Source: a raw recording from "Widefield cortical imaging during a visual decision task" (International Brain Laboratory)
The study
Head-fixed mice turn a wheel to report the side of a visual grating while calcium-dependent fluorescence is filmed live across the dorsal cortex. Mouse line and indicator are not recorded here.

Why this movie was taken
It is one excerpt of many task recordings, not chosen for what it shows, and may be uneventful. Left panel: fluorescence under 470 nm light. Right panel: change from the excerpt's own mean (mid-grey none, white +6%, black -6%), with black outside the analysed area. It is not corrected for blood flow, so changes may be vascular as well as neural. One contrast is used throughout. 417 frames cover 0 to 40.0 s, about 0.1 s apart; scale and orientation are not recorded, so left and right hemispheres cannot be assigned. Grating onsets (side, contrast; outcome): 0.9 s (right 100%; reward 1.1), 3.8 (right 6.25%; reward 4.2), 7.2 (left 25%; reward 8.0), 10.7 (right 0%; reward 11.0), 14.4 (right 100%; reward 14.8), 18.1 (left 6.25%; error 18.4), 22.0 (right 100%; reward 22.7), 25.4 (right 100%; reward 25.6), 28.2 (right 25%; reward 28.5), 31.4 (right 12.5%; reward 31.9), 34.5 (right 0%; reward 34.9), 38.9 (right 12.5%; reward 39.3).

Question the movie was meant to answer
Does fluorescence across the dorsal cortex change during the task, where and when, and does any change relate to gratings or outcomes?

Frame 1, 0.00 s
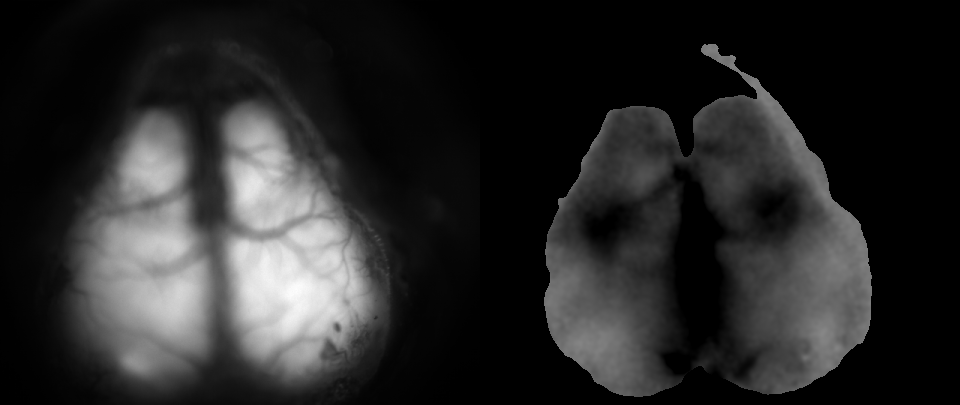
The dorsal cortex of both hemispheres is being filmed, narrowing toward what is probably the frontal pole, with the superior sagittal sinus between them and branching surface vessels absorbing light over the tissue. When cortical neurons fire, calcium entry brightens the indicator. Because the cell type carrying it is unrecorded, each patch reports pooled activity, probably including neuropil, and blood changes are superimposed. In other mouse work, a grating first drives visual cortex at the back, mostly opposite the stimulus. Wheel turning, licking and reward then engage motor and somatosensory areas, often bilaterally. The task probes whether such responses appear here, and whether they follow the grating or the movement and outcome.

Now, 0.9 s before the first grating, most of the cortex lies below its own excerpt average, with posterolateral cortex closest to it. The deepest dips in the hemispheres form two roughly mirror-image patches, probably in limb or neighbouring sensorimotor cortex. Paired low signal fits reduced sensorimotor activity between movements, though the animal's behaviour is not visible. The equally low midline follows the sinus, which holds blood rather than neurons, so a vascular or movement contribution is likely there and may extend into cortex. One frame cannot separate these, nor show whether the signal is falling or recovering.

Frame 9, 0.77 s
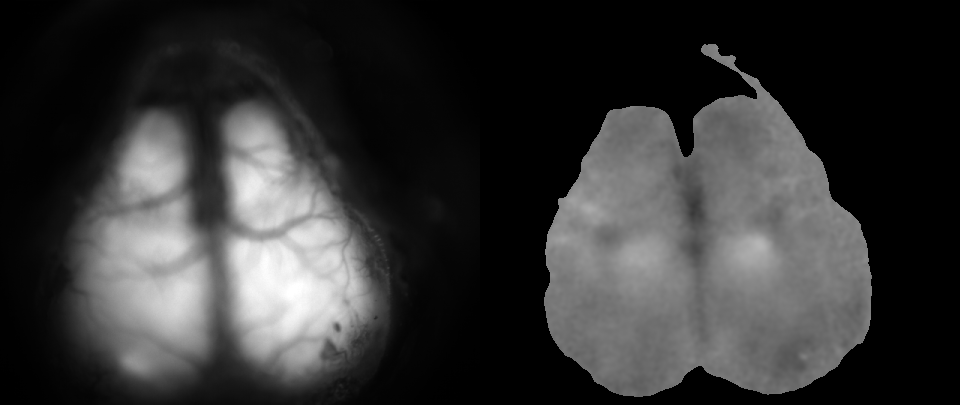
Before any grating appears, paired sensorimotor areas of the two hemispheres become more active. From about 0.67 s, fluorescence rises in two roughly mirror-image patches just behind and medial to the earlier dips, and it is stronger in one hemisphere by 0.77 s. Calcium entry during a bilateral posture or limb adjustment could produce this, probably in hindlimb or trunk cortex, which in mapped mice lies behind and medial to forelimb cortex (PMC10097678). The grating at 0.9 s cannot be the cause, though anticipation could contribute.

The earlier dips outlast a sudden global rise between 0.29 and 0.38 s and then fade over several frames, consistent with local activity recovering separately. The global jump itself is probably not neuronal: within one frame it switches the sinus from far below average to above and outlines large vessels. The sinus keeps its position, so sideways brain movement cannot explain this; a change in depth, venous blood or background light remains possible. Part of the earlier widespread low signal therefore probably reflected this offset rather than quiet cortex.

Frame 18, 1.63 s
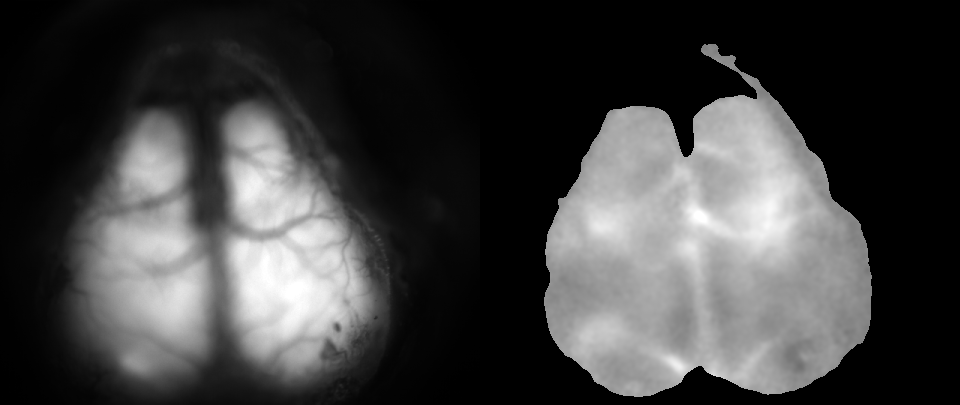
Sensorimotor cortex of both hemispheres fires strongly around the first choice and reward, and then the activity narrows. The paired patches were already growing before the 0.9 s grating. By 1.06-1.15 s they have spread forward and laterally, exceeding +6% in places, most broadly in one hemisphere. This fits neurons engaged by limb movement, probably including the wheel turn rewarded at 1.1 s; reward cannot have started it.

By 1.35 s the medial hindlimb or trunk patches have faded, while more anterolateral foci persist, now stronger in the other hemisphere. Forelimb, whisker or mouth areas may be active there, perhaps with licking, though behaviour is unseen.

Posterolateral cortex, probably visual, rises on both sides by 1.06-1.15 s, about 0.2 s after the full-contrast grating. By 1.54-1.63 s one hemisphere remains near +3% while the other is near +1%. This timing allows a visual response, but the whole cortex gains about 2% in the same frames, so movement-related activity could also carry it. The sinus and large vessels jump at 1.06 s and brighten again by 1.63 s, so those bright lines are probably vascular or optical rather than neuronal.

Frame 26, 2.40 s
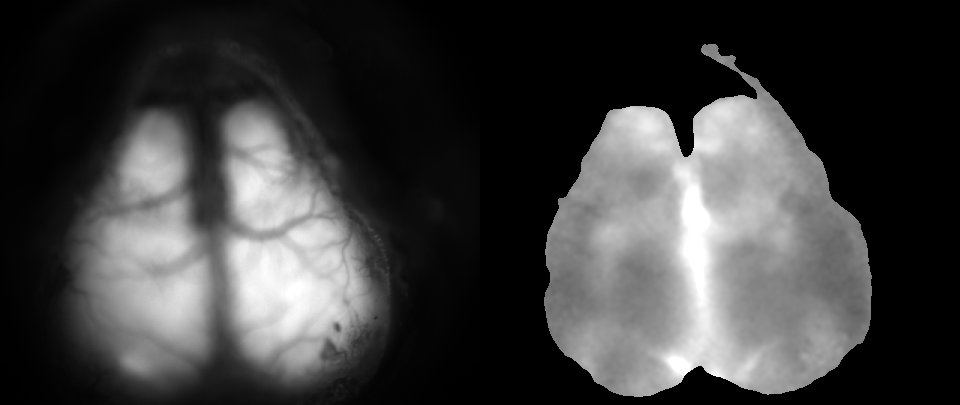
Sensorimotor cortex is winding down about a second after the reward at 1.1 s. The anterolateral foci of both hemispheres stay active until about 1.73 s, then fade by 2.31 s, more slowly in the hemisphere that had become dominant. Spiking has probably dropped while calcium is cleared and the indicator unbinds it, possibly as movement or licking subsides.

Medial cortex behind these foci falls to about its average or slightly below in two mirror-image areas by 2.12-2.31 s, near the earlier hindlimb or trunk response. Reduced firing could do this, but so could increased local blood volume absorbing light, which in other work follows activity by about a second. Frontal cortex stays about 2-3% above average on both sides, as it has since about 1.1 s, outlasting the foci behind it. Continuing activity in frontal motor areas, perhaps with licking, is plausible, though a shared optical offset could contribute.

The sinus flashes at 1.73, 2.02 and 2.40 s, each within a frame or two. At 2.40 s the side veins barely join in and the brightening is centred on the sinus, which favours a brief change in the sinus or in its depth over sideways movement or uniform extra light.

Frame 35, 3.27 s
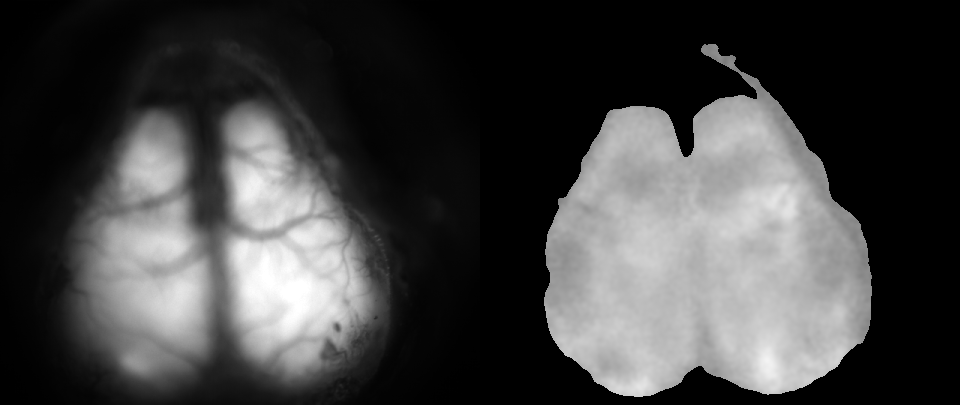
Dorsal cortex is recovering between trials, with one sensorimotor area staying active. The paired medial dips behind the earlier foci fill in gradually from 2.50 s, and by 3.27 s most of both hemispheres sits slightly above average. Such a broad, slow rise could reflect returning background activity, perhaps with arousal or anticipation, but blood volume falling back after the movement response would also let more fluorescence through.

The anterolateral focus of one hemisphere strengthens from 2.60 s to more than +4% and persists, while its counterpart recovers only to about +2%. It outlasts the sinus dimming at 2.98 s, so local firing is plausible, probably in forelimb or whisker cortex, although its fine streaks suggest that small vessels contribute. Posterior cortex, probably visual, also brightens on both sides from about 2.98 s, reaching about +3% before the 3.8 s grating, so that grating cannot be driving it.

Frontal cortex remains about 2-3% above average on both sides after the sinus dims at 2.50 s. The sinus flash therefore does not explain all of the frontal signal, and sustained frontal motor activity remains possible.

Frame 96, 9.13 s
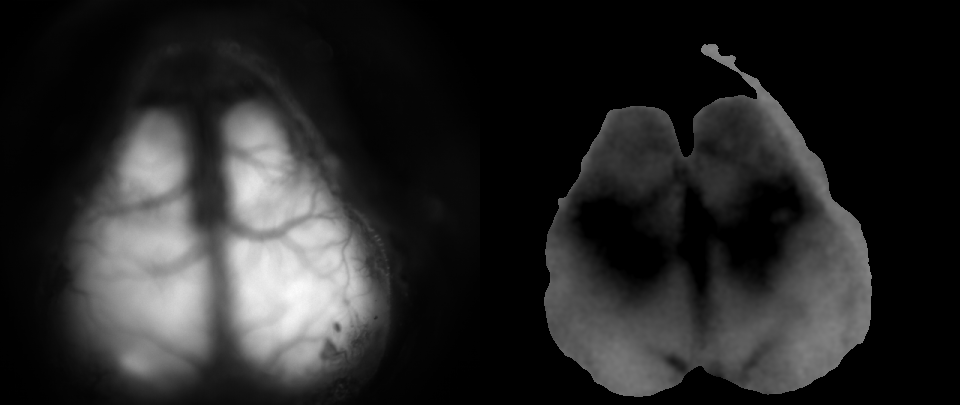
Sensorimotor cortex of both hemispheres passes through two active-then-low cycles, and the left grating is followed by a clearly one-sided visual response. Anterolateral foci peak near the 4.2 s reward and frontal cortex reaches about +5% by 4.4 s, perhaps with licking. By 5.38 s dark branching vessels cross sensorimotor cortex, favouring extra absorbing blood, and anterolateral areas reach about -6% or lower by 5.87-6.25 s. At 6.73 s they remain low while the sinus brightens, which supports a local origin.

A medial patch in one hemisphere precedes the 7.2 s grating, and both sides brighten by 7.50 s, fitting preparation and wheel turning. In that hemisphere posterolateral cortex, probably visual, climbs from below average at 7.31 s to +2% by 7.69 s and nearly +6% by 8.2 s, while the opposite side barely changes. Its onset 0.2-0.3 s after the grating fits crossed visual input, perhaps prolonged as the grating moves with the wheel.

At 8.56 s cortex beside the posterior midline, probably retrosplenial, drops within about 0.2 s on both sides, 0.6 s after reward. A shared pause in firing fits that speed better than blood alone. By 9.13 s sensorimotor areas are low too, from reduced firing, delayed blood volume or both.

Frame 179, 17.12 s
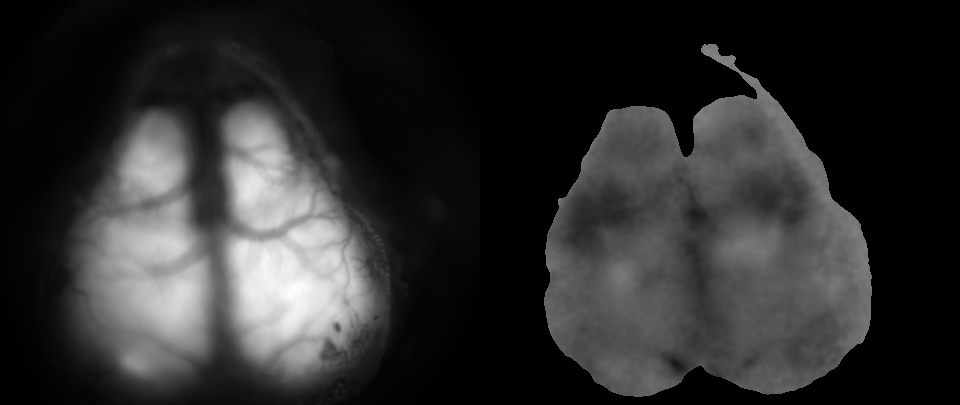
Sensorimotor cortex of both hemispheres repeats its active-then-low sequence in two trials. Around the fourth, with 0% contrast, anterolateral foci are bright by 10.96 s, just before the 11.0 s reward, and exceed +5% by 11.25 s, so no visible grating is needed. Probable retrosplenial cortex dips briefly on both sides at 11.06 s, frontal cortex reaches about +5% by 11.35 s, perhaps with licking, and sensorimotor areas then stay far below average from about 12.0 to 13.6 s.

By 14.23 s they have recovered and a medial patch in one hemisphere is rising, before the 14.4 s grating. By 14.62 s both sides exceed +6% in places, more broadly in the opposite hemisphere, before the 14.8 s reward. Posterolateral cortex rises nearly 3% between 14.52 and 14.81 s in the hemisphere opposite to the one favoured after the left grating, and only about 0.5% in the other. This weak, diffuse asymmetry fits crossed visual input from the full-contrast right grating.

The sensorimotor response largely collapses by 15.3 s. Retrosplenial dips follow by 15.48 s and sensorimotor dips by 15.87 s. Paired patches, probably hindlimb or trunk cortex, then jump up at 16.4 s, strongly in one hemisphere, and fade by 17.12 s while anterolateral areas stay low. With no grating or outcome nearby, a spontaneous posture or limb movement is plausible.

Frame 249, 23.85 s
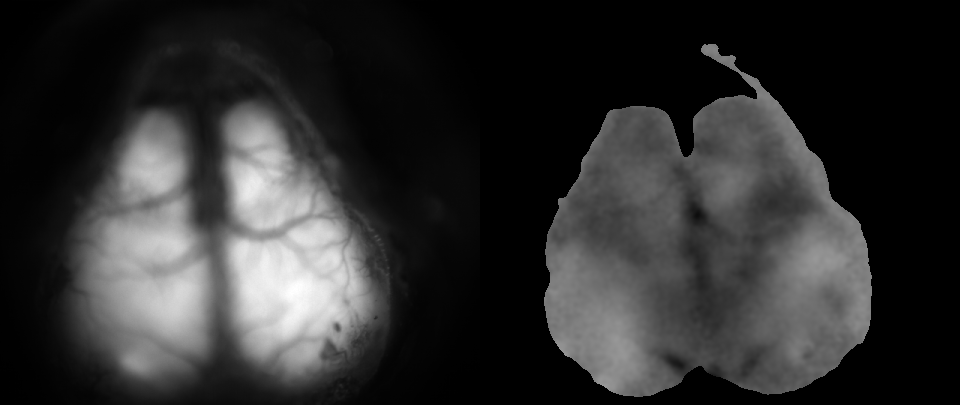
Sensorimotor cortex activates strongly around the only error and again around the seventh trial. Foci rise before the 18.1 s grating and exceed +6% broadly in both hemispheres at 18.46 s, as on rewarded trials, so the large response does not require reward. No one-sided visual response follows this faint grating. By 19.13 s anterolateral areas are slightly below average. Posterior cortex then rises to about +2% on both sides by 19.4 s while the sinus stays bright until about 21.5 s. Errors bring a noise pulse and timeout in this task (PMC12408363), so sound, posture or arousal could contribute, but one error cannot separate them.

A sensorimotor dip persists in one hemisphere to 22.12 s, past the 22.0 s grating, with a small medial remnant at 22.60 s. Anterolateral foci stand out in both hemispheres by 22.60 s, just before the 22.7 s reward, fitting wheel turning and later licking. Posterolateral cortex gains about 2-3% by 22.40 s, only slightly more in one hemisphere, so any visual response is largely hidden by the cortex-wide rise.

The foci largely fade by 23.46 s as posterior medial cortex dips. By 23.85 s sensorimotor areas are low too, from reduced firing, delayed blood volume or both, while posterolateral cortex stays nearer average.

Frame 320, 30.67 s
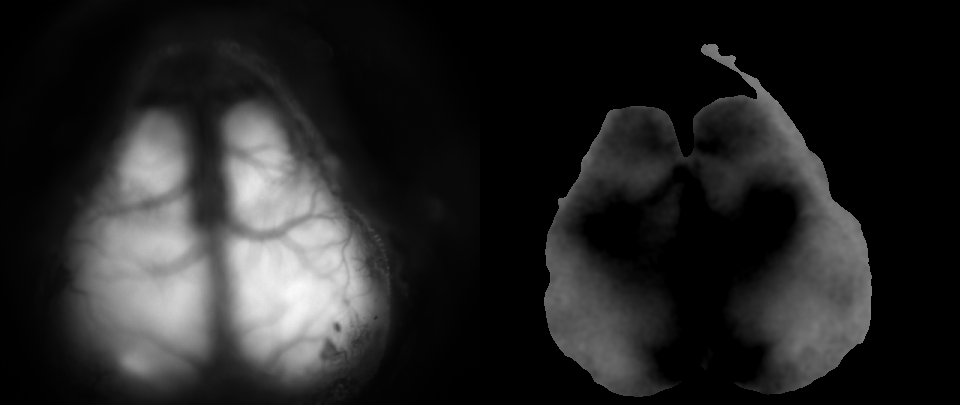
Sensorimotor cortex runs through two more active-then-low cycles, each ending in an equally deep low. Medial patches, probably hindlimb or trunk cortex, are active in both hemispheres by 25.38 s, as the eighth grating appears, and medial and anterolateral foci stand out together by 25.58 s around the 25.6 s reward. Posterolateral cortex gains about 2% on both sides, so this full-contrast grating brings no clear one-sided visual response. Probable retrosplenial cortex dips by 26.06-26.25 s, and sensorimotor areas reach -6% by 26.92 s.

Retrosplenial cortex recovers first, rising beside the posterior midline by 27.79 s. One anterolateral focus is up by 28.0 s and both are bright by 28.27 s, too soon after the 28.2 s grating to be readily explained by it. They strengthen by 28.65 s, exceeding +6% in one hemisphere, around the 28.5 s reward, which fits wheel turning and perhaps licking.

Retrosplenial cortex dips sharply at 29.23 s on both sides, 0.7 s after reward, and partly recovers within 0.2 s, so a shared brief pause in firing is likely. Anterolateral areas are below average by 29.42 s and at about -6% by 30.29 s. By 30.67 s the loss has spread medially and backward, while lateral cortex stays nearer average. Delayed blood volume and reduced firing could both contribute.

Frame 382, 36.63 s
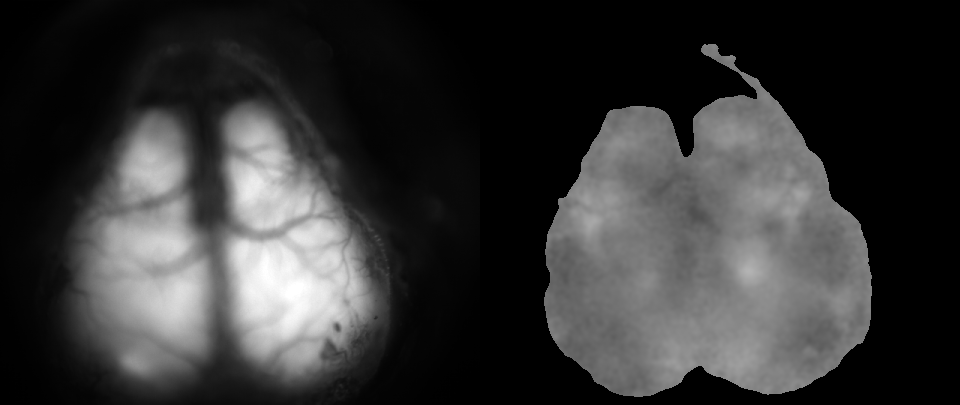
Sensorimotor cortex leaves one deep low, activates very strongly, falls again, and then responds on a trial with no visible grating. The lows fill in by 31.2 s, and anterolateral foci are already bright at 31.54 s, shortly after the 31.4 s grating. By 31.92 s, at reward, both hemispheres exceed +6%, one from anterolateral to medial cortex. No comparable visual response appears. The activity is gone by 32.4-32.7 s, and at 33.37 s anterolateral areas are strongly low again, while probable retrosplenial cortex is near or above average. The dips fill in gradually and are nearly gone by 34.23 s.

By 34.62 s, paired medial patches, probably hindlimb or trunk cortex, accompany an anterolateral rise. By 35.00 s the medial patches have faded and anterolateral foci dominate, as on the first trial. With 0% contrast at 34.5 s, no visible grating can drive this; postural adjustment, then wheel turning and perhaps licking fit better, though a trial-start sound could contribute.

The foci fade by 35.38 s, but no deep dip follows by 36.63 s, only a modest medial patch, mainly in one hemisphere. Deep lows therefore do not follow every response; continuing activity may offset falling light, or this shorter response may recruit less blood. The sinus flash at 36.06-36.25 s is again brief and separate from the cortical pattern.

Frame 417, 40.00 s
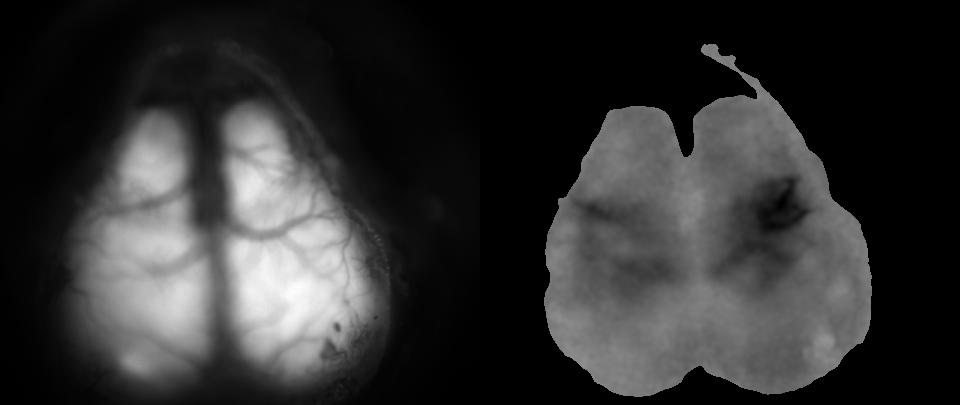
Sensorimotor cortex activates strongly between trials before turning low. By 37.21 s, medial patches, probably hindlimb or trunk cortex, and anterolateral areas are active in both hemispheres. By 38.27 s one hemisphere exceeds +6% across a broad focus spanning both, while in the other the anterolateral part has faded to about average and the medial part persists. This precedes the 38.9 s grating by 0.6 s and follows the last reward by over 3 s, so spontaneous limb or body movement is the likeliest cause. Gratings in this task wait for a still wheel (PMC12408363), so turning the wheel could also explain why this is the longest gap between an outcome and the next grating.

The foci are already weakening at 38.85 s and are threaded by dark streaks. Frontal cortex peaks near +5% on both sides at about 39.5 s, 0.2 s after the 39.3 s reward, perhaps with licking, while probable retrosplenial cortex dips. By 40.00 s sensorimotor areas are low, deepest where the strongest focus had been. That match and the branching dark streaks favour delayed blood volume, though reduced firing may contribute.

The faint grating brings no clear one-sided visual response.

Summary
Spiking lets calcium into cortical neurons and brightens the indicator, while blood absorbs light. Over 40 s, sensorimotor cortex of both hemispheres repeatedly went from low to active to low. Medial patches, probably hindlimb or trunk cortex, sometimes rose first (0.67-0.77, 7.12, 14.23 s), and anterolateral areas, perhaps forelimb, whisker or mouth cortex, were strong around choices, including the error (18.46 s). Similar activity between trials (16.4, 37.21-38.27 s) shows that the pattern does not need a grating. Frontal cortex of both hemispheres usually peaked 0.1-0.35 s after the outcome, perhaps with licking, but also after the error.

Deep lows followed most outcomes, reaching about -4% to below -6% in anterolateral areas, but not after 1.1 or 34.9 s. Dark branching vessels (5.38, 40.00 s) support delayed blood volume; reduced firing may add to it. The sinus darkens in several lows, but the light lost there is similar to that lost in adjoining cortex, as expected partly from scattered cortical fluorescence.

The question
The movie answers partly. Fluorescence clearly changes during the task, most in sensorimotor cortex. Anterolateral signal rose by about 3% or more in the half second before nine of twelve gratings. Gratings in this task wait for a still wheel (PMC12408363), so preparation, posture or recovery from the preceding low fits this early rise better than wheel turning. Later activity probably adds the turn and licking.

A grating-related response is also likely. After the left 25% grating (7.2 s), posterolateral cortex of one hemisphere climbed from 7.4 s to nearly +6%, with almost no change opposite. After the right 100% grating at 14.4 s the other hemisphere gained nearly 3%, against about 0.5%. This reversal fits crossed visual input. The other right full-contrast gratings (0.9, 22.0, 25.4 s) gave posterolateral rises on both sides with little asymmetry, and faint or 0% gratings gave no clear one-sided response. Single trials cannot settle it. Outcome effects cannot be separated from movement or licking, and there was only one error.

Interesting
1. Probable retrosplenial cortex dipped briefly on both sides about 0.4-0.7 s after several rewards (8.56, 15.48, 23.37, 26.06, 29.23 s), often recovering within 0.2-0.3 s. Such speed suggests a shared pause in firing. Similar dips near choices (11.15, 14.9 s) and between trials (30.67 s) mean reward is not the only trigger. Confidence is moderate for the timing, low for the cause. Blood-corrected imaging, lick times and many errors would test it.

2. Medial patches reached half their rise 0.1-0.3 s before anterolateral areas on about half the trials, and together with them or later on the rest. Trunk or hindlimb adjustment may sometimes lead. Confidence is low; limb tracking and sensory mapping would test it.

3. The deepest dip at 40.00 s lies where the strongest focus stood at 38.27 s, with branching dark streaks, as expected if vessels dilate after local firing. Yet two strong responses had no deep low, perhaps because activity continued. Confidence is moderate. Interleaved calcium-independent illumination would separate blood from reduced firing.

4. After the only error the sinus stayed bright until about 21.5 s, while it darkened after most rewards. Posture or venous volume may differ, but one error proves nothing; body video and many errors would test this.

